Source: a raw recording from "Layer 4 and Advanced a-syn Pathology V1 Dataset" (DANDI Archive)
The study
Alpha-synuclein preformed fibrils, which seed Lewy-like aggregates, were injected into mouse primary visual cortex (V1), and neuronal calcium was imaged there in vivo, in layer 4 at 3-6 months and in Thy1-jRGECO1a mice at 11-13 months. The files do not say which mice got fibrils and which, if any, were controls.

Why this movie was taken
It is one of many recordings collected to follow cortical activity at an advanced stage after injection; nobody chose it for what it shows, and it may be uneventful. It is a spontaneous activity run in a live Thy1-jRGECO1a mouse, 12 months after injection. Two-photon imaging shows jRGECO1a, a red calcium indicator in excitatory neurons that brightens when they fire; it does not label aggregates. Left: fluorescence. Right: rise above each pixel's 30th percentile in this clip (dF/F, black 0% to white +37%), same field; fine speckle is noise and embossed edges are tissue motion. The clip is a 59.6 s excerpt (raw frames 274-873 of 3000, 10 Hz), 4 averaged per frame, about 0.4 s apart, rigidly aligned and smoothed in space and time, so brief events are blurred. Bleaching is uncorrected. Scale not recorded; the picture may be rotated or mirrored.

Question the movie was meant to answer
What spontaneous calcium activity, if any, do excitatory neurons in this field show, where and when, and is it distinguishable from noise, tissue motion or slow brightness drift?

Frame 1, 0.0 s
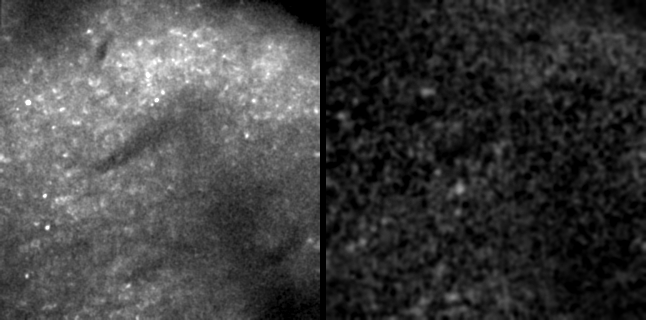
Excitatory neurons of mouse primary visual cortex fill this field, their processes packed into a bright, grainy neuropil. When such a neuron fires, voltage-gated channels admit calcium, which binds the calmodulin part of jRGECO1a and makes it fluoresce more; pumps and buffers then clear the calcium over a fraction of a second or longer. Without a stimulus, recurrent cortical and thalamic input normally still drives sparse firing in single cells and shared waves of activity across the neuropil. The experiment asks how much of this persists a year after fibril injection, though this animal's treatment is not stated and aggregates are not labelled.

At this moment the network is mostly quiet: dF/F sits close to baseline, with only a few small, weak spots that could be active somata or processes, or noise. Later frames must show whether they rise and decay as calcium transients do. The dark oblique band is probably a blood vessel, which lacks indicator and shadows tissue beneath it. The compact bright puncta in the raw fluorescence stay inconspicuous in dF/F, so their brightness does not mean firing; they may be indicator trapped in lysosomes, known for jRGECO1a, or age-related lipofuscin.

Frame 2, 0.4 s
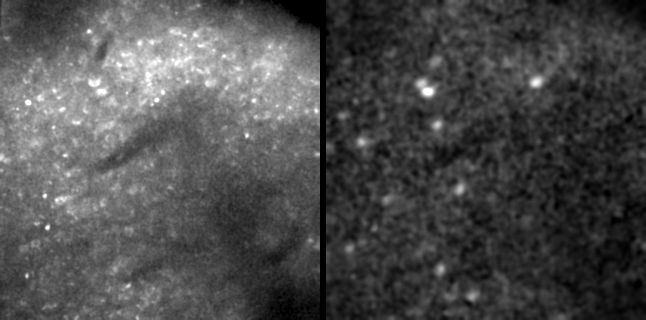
A scattered group of excitatory neurons fires almost together, so calcium enters their cell bodies and jRGECO1a brightens within about 0.4 s. The strongest response comes from two neighbouring cells on one side of the vessel, which now also stand out in the raw fluorescence. Another neuron across the field rises strongly, and several more light up weakly. These are compact, cell-sized gains without the paired bright and dark edges that tissue motion would produce, and they are too fast and local for drift. One of the weak spots in the first frame was probably the start of the pair's transient, and the spot below the vessel has persisted, so it is unlikely to be noise.

The surrounding neuropil also brightens slightly and diffusely, consistent with many axons and dendrites becoming active at once. A shared recurrent or thalamic input probably recruited these cells, although one coincidence cannot establish that, and temporal smoothing hides their firing order.

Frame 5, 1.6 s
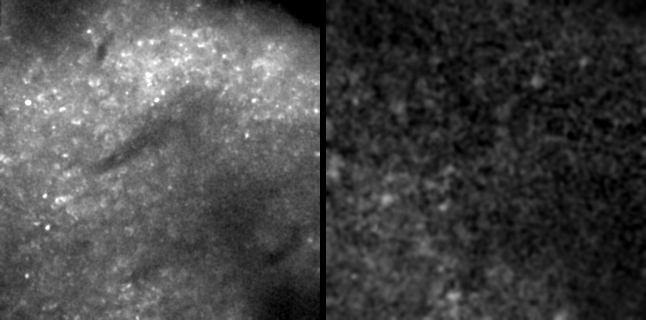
The synchronous burst ends: the firing stops or slows, and the neurons clear their calcium. The neighbouring pair and the strong cell across the field peak near 0.8 s, dim by 1.2 s, and are nearly back to baseline now, with only a faint remnant in the lone cell. The weaker cell near the vessel and the one below it fade sooner, probably because they fired fewer spikes. This rise and decay in fixed, soma-sized spots supports calcium transients over noise, and rules out slow drift. Pumps and exchangers extrude calcium while buffers bind it, so jRGECO1a loses calcium and dims.

The upper neuropil falls with the burst cells, while the lower-left neuropil, which rose with the burst, stays about 5% up and holds a few weak spots. Axons and dendrites there may stay active longer, or fresh input may arrive as the burst ends; a slight change in focal depth could also produce the contrast between the two regions.

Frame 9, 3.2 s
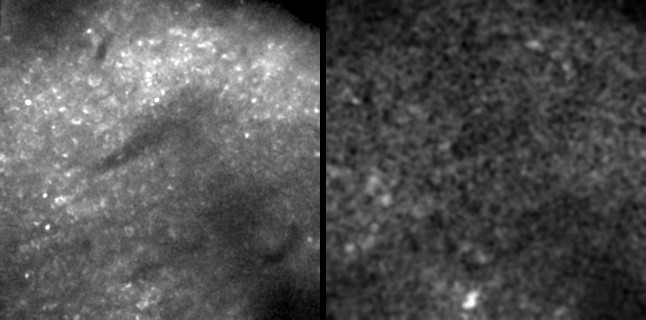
Firing is now staggered, with single excitatory neurons active in turn rather than in one burst. One cell on the left, already weakly lit during the first burst, takes up calcium until about 2.4 s, stays bright at 2.8 s and has lost roughly 40% of its peak by 3.2 s; it also brightens briefly in raw fluorescence. As it declines, two abutting sources near the lower edge light up in sequence: the first from 2.4 s with a peak at 2.8 s, the second from 2.8 s, and now the strongest signal in the field. They are probably neighbouring somata. Their separate time courses support local spiking, probably sparse recurrent drive, over whole-field motion. Nothing shows that one cell excited the other.

The lower-left neuropil never returns to baseline, and by 3.2 s the whole field has begun to brighten, right side included. This could be shared synaptic activity reaching many axons and dendrites. The curved dark structure at lower right, probably a vessel, also becomes slightly more sharply outlined, so a small depth shift remains an alternative. The faint spots now appearing elsewhere are still too brief to call.

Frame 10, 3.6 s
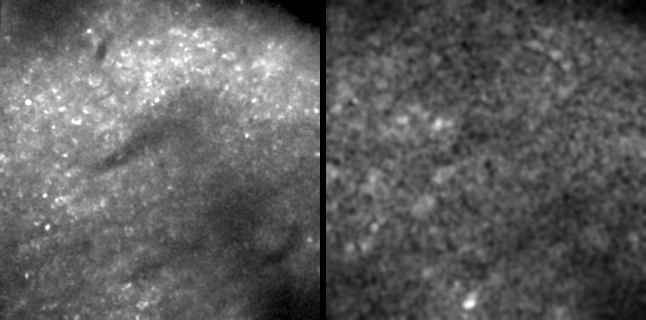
A new, small group of excitatory neurons beside the oblique vessel, on its upper left side, probably begins to fire. Two compact spots there brighten from near baseline within 0.4 s, with weaker gains between and next to them, and the surrounding neuropil rises diffusely. Nearby cells rising together suggests shared local or thalamic input reaching their dendrites, but the gains are modest and need to decay in place to count as transients. The cell at the lower edge is still bright, so it is either still firing or slowly clearing calcium from several spikes, while the weak spots on the left have mostly dimmed.

Motion still matters: the curved vessel at lower right changes outline again, and one small punctum at far left carries a dark edge, so tissue there has shifted slightly. The weaker new spot sits on a structure already bright in raw fluorescence, so it is less secure than the stronger one. The broad neuropil gain may partly reflect a depth change.

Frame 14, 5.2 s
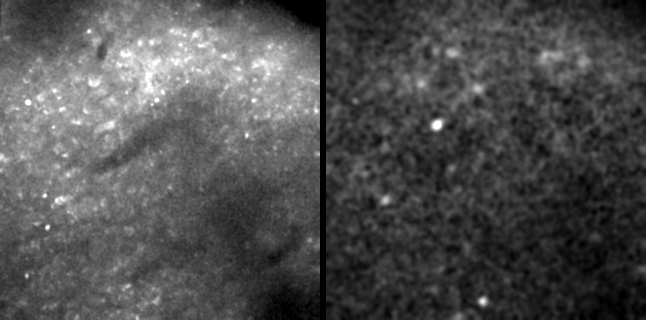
The neuron beside the oblique vessel fires strongly, settling the earlier doubt, in the middle of a gain that sweeps the whole field. Its calcium climbs steeply by 4.0 s, stays on a plateau to 4.8 s and is declining by 5.2 s, with the soma also brightening and dimming in raw fluorescence. The plateau suggests several spikes, since this indicator has a half-decay well under half a second in Thy1 mice (PMC6181368). A far-left cell rises with it but has faded by 5.2 s, probably after a shorter burst. The weaker companion seen at 3.6 s merges into a diffuse patch that fades, so it does not hold up as a separate cell.

The neuropil gains about 10-14% in every part of the field at 4.0-4.4 s, then falls. Shared synaptic and axonal activity fits, but the vessel brightens by the same fraction, probably because out-of-focus neuropil light fills it, so a brightness or depth change is not excluded. As the gain subsides, the lower-left cell active at 2.4 s fires again and a cell beside the now-quiet lower-edge pair lights up, both from 4.8 s. Firing has passed to different cells, but nothing shows that the first burst drove them.

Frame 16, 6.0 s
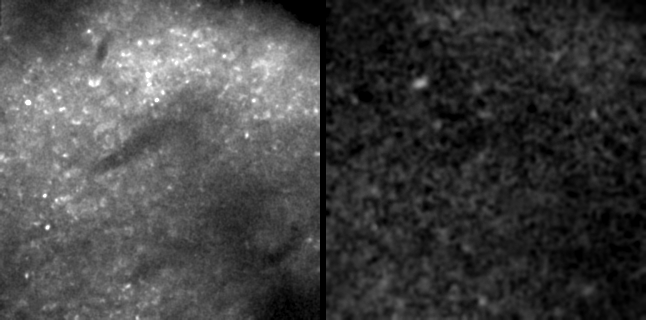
The active episode winds down and the network returns to near baseline. The vessel-side neuron drops steeply by 5.6 s and is only a faint trace at 6.0 s, so its spiking has slowed or stopped and extrusion and buffering now outpace calcium entry; its soma dims in raw fluorescence too. The lower-left cell is already lost by 5.6 s, while the one near the lower edge stays bright then and fades by 6.0 s. These staggered declines suggest that each cell's burst ended separately, although smoothing limits the timing.

One upper-left cell, weak at 5.2 s, peaks near 5.6 s and remains the strongest at 6.0 s, probably a late burst. It lies on a structure already bright in raw fluorescence, and its spot has become slightly elongated while small dark spots appear elsewhere, so slight motion may contribute. The neuropil dims broadly, consistent with shared synaptic and axonal activity subsiding, but a depth change could deepen the drop.

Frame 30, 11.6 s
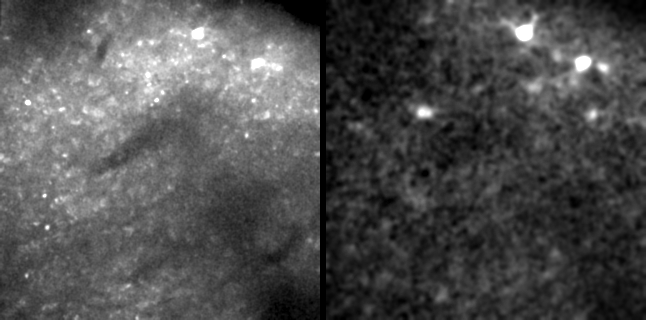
The lull ends in a new, much stronger burst, as two excitatory neurons in the upper right take up enough calcium to exceed the +37% display limit and stand out clearly in raw fluorescence. Both rise by 10.8 s and are past the limit by 11.2 s, probably because closely spaced spikes admit calcium faster than it is cleared. Fine branches radiate from the uppermost soma, probably dendrites loaded by back-propagating spikes or synaptic input. A cell beside the oblique vessel and a small source next to the second cell become nearly as strong by 11.6 s, another below the pair peaks at 11.2 s, and the neuropil around them rises diffusely. Shared input could recruit this group, although other weak spots at 10.8 s have already faded.

Before this, the late upper-left cell went quiet by 6.8 s. The second strong cell was itself weakly active from 6.4 to 8.0 s, so it joined the burst after an earlier small response; an elongated signal nearer the field's centre at 7.6-8.0 s was probably activity in a process. A slight depth shift may alter faint structures, but cannot readily explain such large, soma-confined gains.

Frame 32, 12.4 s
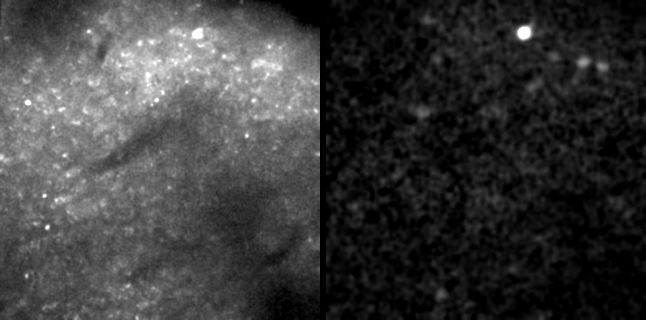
The shared burst breaks up, with most recruited neurons clearing their calcium while the uppermost cell stays loaded. That soma remains above the display limit at 12.4 s, though its saturated area shrinks, so it is probably already declining from a longer or denser spike train. Its fine branches, still visible at 12.0 s, are nearly lost by 12.4 s. This fits thin dendrites clearing calcium faster than the soma because they have more membrane per volume, although their weaker signal would also vanish first.

The second strong cell falls steeply to a faint remnant and dims in raw fluorescence. Its small neighbour, perhaps another soma or a process, brightens slightly until 12.0 s before falling, so it is not simply tracking that cell. The cell beside the oblique vessel fades more gradually, while the one below the pair is gone by 12.0 s. These different decays support separate calcium transients. The neuropil also dims, probably as shared synaptic and axonal activity subsides, but a slight depth shift could contribute.

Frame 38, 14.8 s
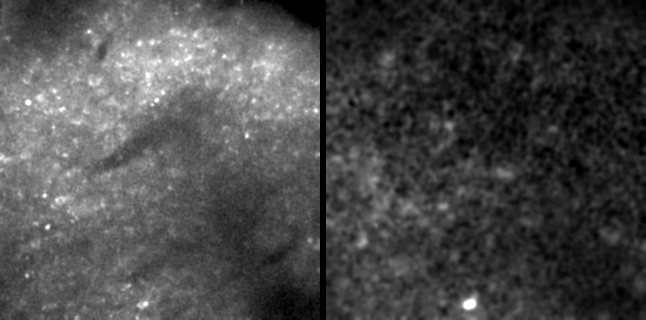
A new cell near the lower edge now dominates as the earlier burst finishes clearing. The uppermost neuron falls below the display limit after 12.8 s, is faint by 13.2 s and is gone by 14.0 s, as expected when spiking stops and calcium is extruded. A cell at the lower-left end of the oblique vessel rises at 12.8-13.2 s, then fades. Beside the vessel, where one cell has just cleared, a spot slightly to its side is lit from 12.8 to 13.6 s, so a neighbouring cell has probably taken over.

The lower-edge neuron appears at 14.0 s, passes the display limit by 14.4 s and stays there, with its soma brightening in raw fluorescence. It occupies the spot that was strongest at 3.2-3.6 s, so the same cell has probably fired again. This steep, confined rise fits a dense spike train. A weaker spot beside it was lit from 13.6 s, but need not have driven it.

The lower-left neuropil brightens by 14.8 s, probably from shared synaptic and axonal activity, though a slight tissue shift at the same time could also do this.

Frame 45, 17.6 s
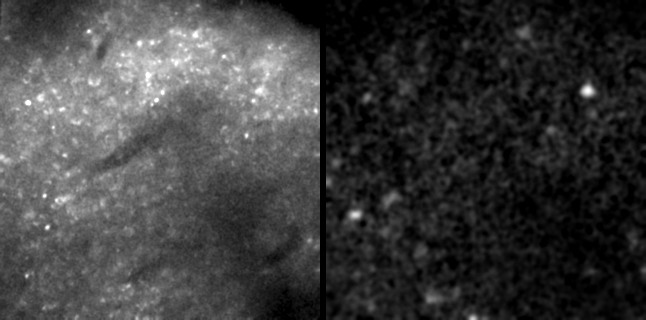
Firing passes through a new, spatially scattered set of excitatory neurons. The lower-edge cell clears most of its calcium by 15.2 s, so its dense spike train was probably brief. Meanwhile a small spot left of centre brightens, persists to 16.0 s and then fades. One left-side cell fires from 15.6 s to about 16.8 s, and as it declines its lower-left neighbour rises by 16.8 s and peaks at 17.2 s. The neighbour, an upper-right cell and two spots near the lower edge all light up between 16.0 and 16.8 s, which suggests shared input. By 17.6 s most are dimming, with the upper-right soma still strongest; its brief brightening in raw fluorescence supports real calcium entry.

The diffuse neuropil gain subsides by 16.0 s, returns weakly and falls again. A paired bright and dark line along the oblique vessel at 15.2-15.6 s, and dark spots beside the left cells, point to slight tissue motion or a change in vessel calibre, so the left cells' shapes are less reliable than their sequence.

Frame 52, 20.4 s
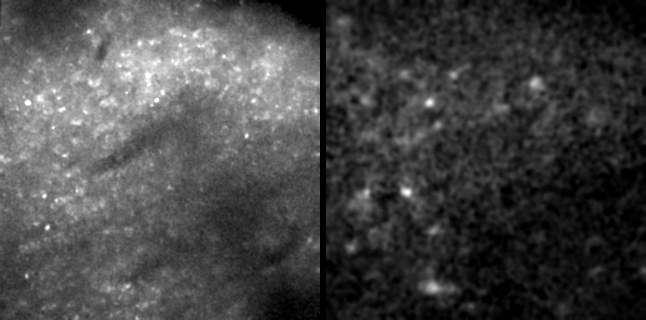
Activity passes from the left of the field to a cluster on the upper left side of the oblique vessel. As the left-side cell fades, a source abutting it brightens from 17.6 s, passes the display limit by 18.4 s and stands out in raw fluorescence beside the first cell's ring, so a second neuron has probably fired there. A far-left cell and one near the lower edge rise with it, while the upper-right soma clears its calcium. The left cells are largely lost by 19.2 s, when the lower neuropil also dims.

A neuron in the upper-left cluster rises from 18.8 s, saturates at 19.6-20.0 s and is well past its peak by 20.4 s, with a faint extension that is probably a dendrite. The vessel-side neuron that fired at 4.0-5.2 s, another nearby spot and the upper-right cell of the first burst overlap its transient more weakly, consistent with shared input. Their unequal declines support separate sources.

As these fade, another left-side cell and a lower-edge patch become prominent. The neuropil brightens across the field by 20.4 s, most in the upper left, probably through shared synaptic and axonal activity, although slight refocusing could contribute.

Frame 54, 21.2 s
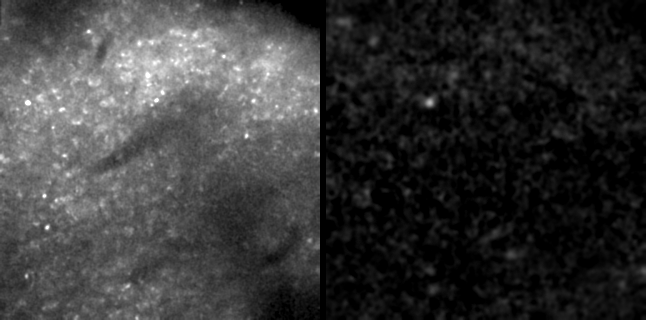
The scattered active episode collapses, leaving one excitatory neuron in the upper-left cluster clearly calcium-loaded. It is the cell that saturated at 19.6-20.0 s. The upper-right and lower-edge cells fade first, by 20.8 s, while the left-side cell dims more gradually and its far-left neighbours persist. A cluster cell with a thin extension, probably a dendrite, also holds its signal at 20.8 s. By 21.2 s nearly all of these are at or close to baseline. These unequal declines fit separate spike trains ending as calcium is cleared. The surviving soma has fallen to about half its peak and then holds steady at 20.8-21.2 s. Because the indicator's half-decay is only about 0.1-0.2 s in Thy1 mice (PMC6181368), that shelf probably reflects continued or renewed spiking.

The neuropil darkens in two steps, first on the lower right and then across almost the whole field, consistent with shared synaptic and axonal activity subsiding. The vessel outlines do not change measurably with this drop, so a depth shift is possible but not shown. The faint streak and spot emerging in the lower field are too weak to be called firing.

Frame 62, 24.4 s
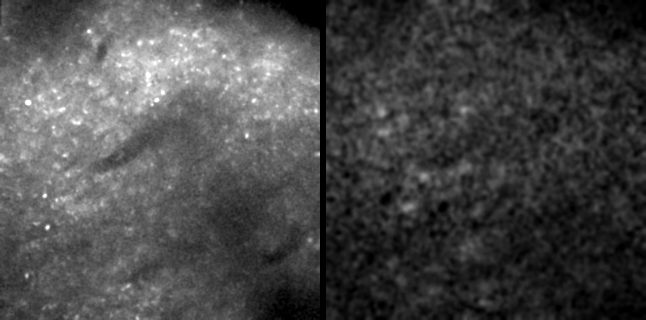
The network passes through its quietest stretch so far, and then shared activity begins to build again. The surviving upper-left neuron dims by 21.6 s and is lost by 22.0 s, so its spiking has stopped and its calcium has been cleared. The lower-field spot lasts only to 21.6 s and remains uncertain.

Even with the neuropil at its lowest, a few cells stay active. One below the oblique vessel, at the spot lit in the first burst, holds its signal from 22.4 to 23.6 s, and an upper-right cell brightens at 22.4-22.8 s. A lower-left cell emerges at 22.8 s, is the strongest in the field at 23.2-23.6 s and fades by 24.0 s, a full transient at a spot that was also active near 20.0 s. This suggests that sparse firing does not need strong population drive.

The neuropil then brightens broadly by 24.0-24.4 s, less so at lower right at first, probably as shared recurrent or thalamic input returns to axons and dendrites. A left-side cell peaks at 24.0 s and dims as several weaker spots emerge, some near the vessel. Dark spots beside the lower-left signals point to slight tissue shift, so a depth change may contribute to the recovery.

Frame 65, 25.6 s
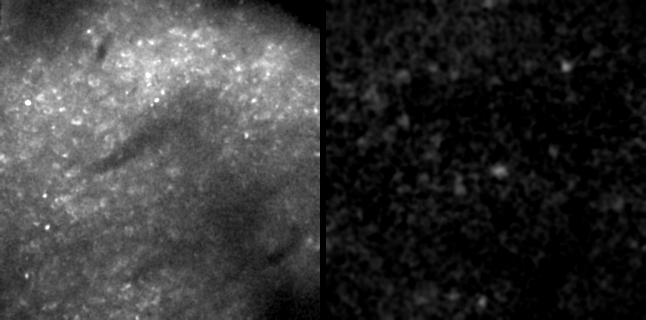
The gathering activity briefly recruits several excitatory neurons, then ends cell by cell as the neuropil falls quiet. At 24.8 s, a left-side cell, one at the lower-left end of the oblique vessel, one on the vessel's lower right side and one near the lower edge are all bright. The lower-edge one sits where a cell fired at 4.8-5.6 s, so it has probably fired again. Their near-simultaneous rise over elevated neuropil fits shared recurrent or thalamic input.

The left-side cell fades first and the vessel-end cell next, while the lower-edge cell holds its calcium until 25.2 s before dropping. The cell on the vessel's lower right side outlasts them, dimming only modestly by 25.6 s with its soma still visible in raw fluorescence, so it probably fired longer. An upper-right cell joins only at 25.2 s and also persists, which argues against one common burst.

The neuropil dims at 25.2 s, then steeply almost everywhere, probably as synaptic and axonal activity subsides. Vessel outlines show no measurable change across the drop, so although a depth shift cannot be excluded, nothing here points to one, and it could not easily explain the surviving cells.

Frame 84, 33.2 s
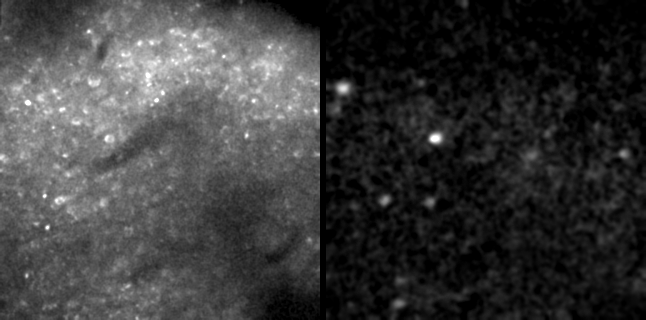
The network stays in a low, flickering state and then recruits a new scattered group of excitatory neurons. Both cells that survived at 25.6 s have cleared their calcium by 26.8 s, when the neuropil is also low. Activity then turns over: a weak pair on the left at 26.8 s, spots at upper right and beside the oblique vessel at 28.0 s, more of the upper right with its neuropil at 28.4 s, then at 29.2-29.6 s the vessel-side neuron that fired at 4.0-5.2 s, again brightening in raw fluorescence. Two left-side cells and one at the lower edge follow, peaking near 31.2 s. By 32.0 s almost all are quiet.

At 33.2 s the vessel-side spot seen weakly at 28.0 s reaches the display limit, so this cell probably fires a denser spike train now; it is a separate neighbour of the one active at 29.2 s. Its soma appears as a bright ring, as expected for an indicator kept out of the nucleus by an export signal (PMC6181368). A far-left cell and several weaker ones are active too, suggesting shared input, while the central and lower neuropil brightens modestly as the top darkens, so a depth shift may contribute to that diffuse change.

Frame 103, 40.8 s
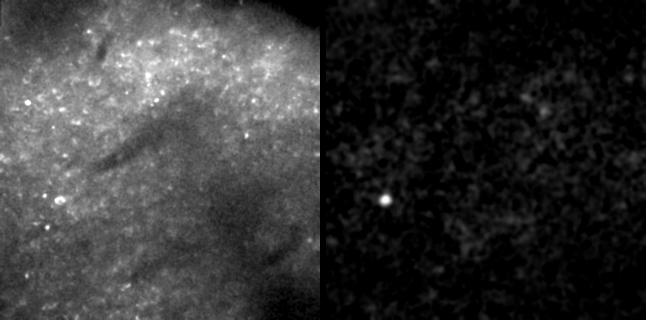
The network falls back into a weak, sparse state, from which one excitatory neuron fires strongly. The vessel-side cell, the far-left cell and their weaker companions are all near baseline by 34.4 s, so their bursts were short and their calcium was cleared within about a second.

A left-side neuron, weakly active at 33.2 s, shows a faint, less secure signal at 35.6 s, brightens moderately at 38.4 s, is quiet at 39.6 s and reaches the display limit at 40.8 s, when its soma also stands out in raw fluorescence. Its repeated return at one spot fits intermittent spiking, now probably a denser train. With few other cells active and little neuropil gain, this burst does not seem to need a field-wide event, though a local or unlabelled input could drive it.

The neuropil brightens in the lower field at 35.6 s while the upper field darkens, then reverses weakly by 36.8 s; slight depth or tilt changes probably explain this better than a travelling wave.

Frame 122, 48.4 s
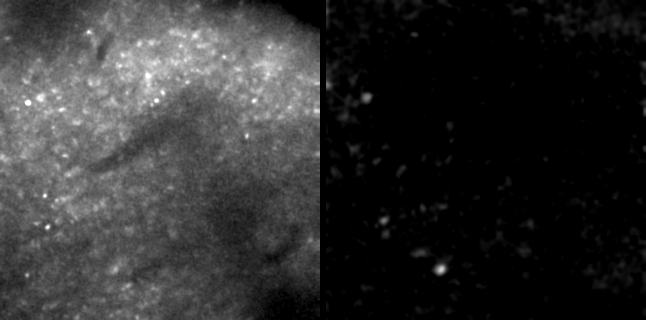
Excitatory neurons keep firing in turn, in sparse and changing sets, largely independently of the diffuse background in this stretch. The left-side neuron is still strongly loaded at 42.0 s but back at baseline by 43.2 s, so it probably fired a longer or repeated spike train before extrusion caught up.

The neuropil brightens broadly by 43.2 s with no strongly active soma, perhaps from shared subthreshold or axonal activity. As it subsides, one upper-field cell fires at 44.8 s. It is fading when two upper-right cells peak together at 45.6 s, one of them past the display limit. They are the same two somata that saturated at 11.6 s, and the cell below them joins weakly as it did then, so this small group has probably been recruited again by common input. They have cleared by 47.2 s. At 48.4 s a lower-field cell and a far-left cell are active, both visible in raw fluorescence, with the neuropil back near baseline.

The upper-field gain at 42.0 s ends along a nearly straight edge, and at 47.2 s the gain switches to the lower field while the tissue jitters sideways by a fraction of a pixel; motion during scanning or tilt explains this better than a travelling wave.

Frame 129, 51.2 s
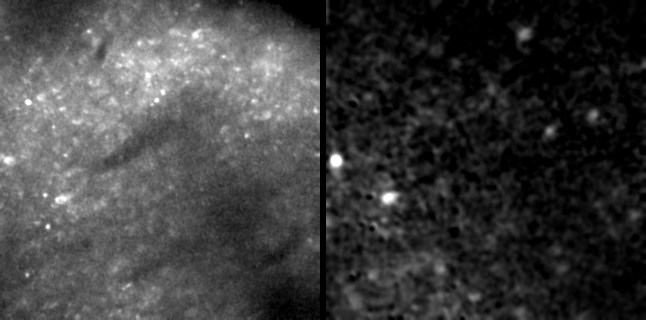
The network passes through another trough and then starts a strong, staggered recruitment. The lower-field cell and the far-left cell clear their calcium by 49.6 s, while a neuron beside the curved vessel peaks near 49.2 s and fades too. By 50.4 s, firing resumes with the neuropil still low: a right-side cell, lit since 50.0 s, and a left-side cell brighten, and the lower-field cell loads again at its original spot, suggesting a second spike train.

The left-side cell climbs until 51.2 s and its abutting neighbour, the one that fired at 18.4 s, joins it. A neuron at the far-left edge, also active at 18.0-18.8 s, rises from a weak spot to the display limit within 0.4 s; all three stand out in raw fluorescence, so dense spiking is likely. The right-side and lower-field cells are already declining as two upper-right cells from the 11.6 s group light up again.

The neuropil brightens first on the left, then broadly, perhaps through shared recurrent or thalamic input. However, the curved vessel blurs and the tissue pattern here departs further from its average than at almost any other time, so tissue shift probably contributes to this diffuse gain but cannot easily explain the saturated somata.

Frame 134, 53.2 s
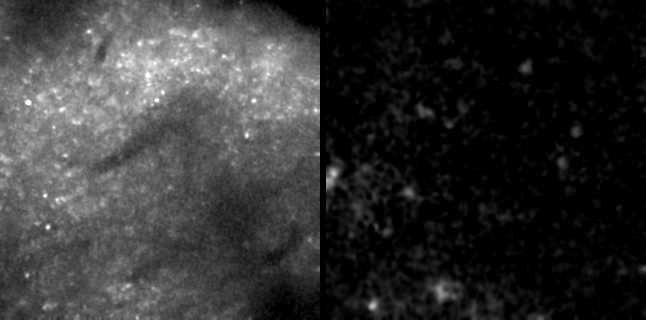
The recruitment passes through several groups of excitatory neurons before the network collapses toward baseline. The far-left neuron peaks at 51.6 s and stays saturated to 52.4 s, when a second source appears beside it, lower in the field. The first dims while the second peaks at 52.8 s; the two lie about a cell's width apart, many times the sub-pixel tissue shift at this moment, so a close neighbour probably fired about a second later. The left-side cell drops steeply by 52.0 s as calcium clears, and a weaker spot near it, the one active at 20.4 s, peaks at 52.8 s.

A trio on the oblique vessel's upper left side rises together at 52.0 s and holds to 52.8 s, suggesting shared input. The earlier upper-right cells fade as two others farther down the right side take over by 52.4 s. By 53.2 s most are faint, yet a lower-edge patch and a nearby spot brighten, so firing has not stopped everywhere.

Neuropil gain reaches about 16% in the lower left but only 4% in the upper right, then subsides. The curved vessel blurs and sharpens again over the same second, and the upper-field darkening at 51.6-52.0 s has a horizontal boundary, so motion during scanning probably exaggerates this rise and fall.

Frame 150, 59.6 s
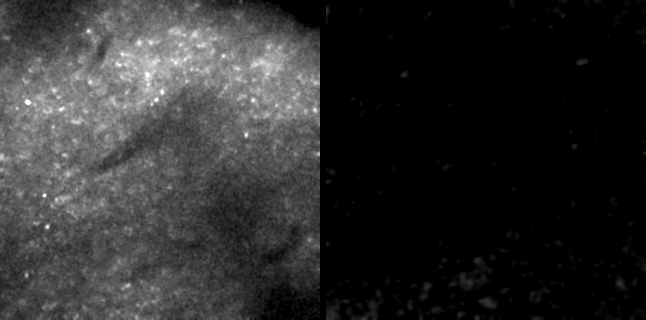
The network quietens through a few isolated firings and one last small shared event. The left-side neuron active many times before is strongly calcium-loaded at 54.0-54.4 s while the neuropil is in a trough. Its soma brightens in raw fluorescence too, and a thin extension, probably a proximal dendrite, points toward the oblique vessel. By 55.2 s it is nearly clear, so its spike train was probably short. A lower-edge cell is active at 55.2 s. At 55.6-56.0 s about half a dozen upper-field cells brighten together weakly as the upper neuropil gains about 6%, including the second upper-right cell of the 11.6 s burst and two that lit up near 24.8 s; a lower-field cell peaks at 56.0 s. Their overlap fits shared input. A weak far-left signal spans 57.6-58.4 s, and by 59.6 s no strong soma remains.

The black background overstates this silence. The whole field has dimmed by about 10% since the start, bright puncta included, through bleaching or slow depth creep, and values below the fixed baseline show as zero, so weak firing is harder to see now. Soma-sized transients support sparse, intermittently shared spontaneous firing. None of this can be attributed to fibrils here.

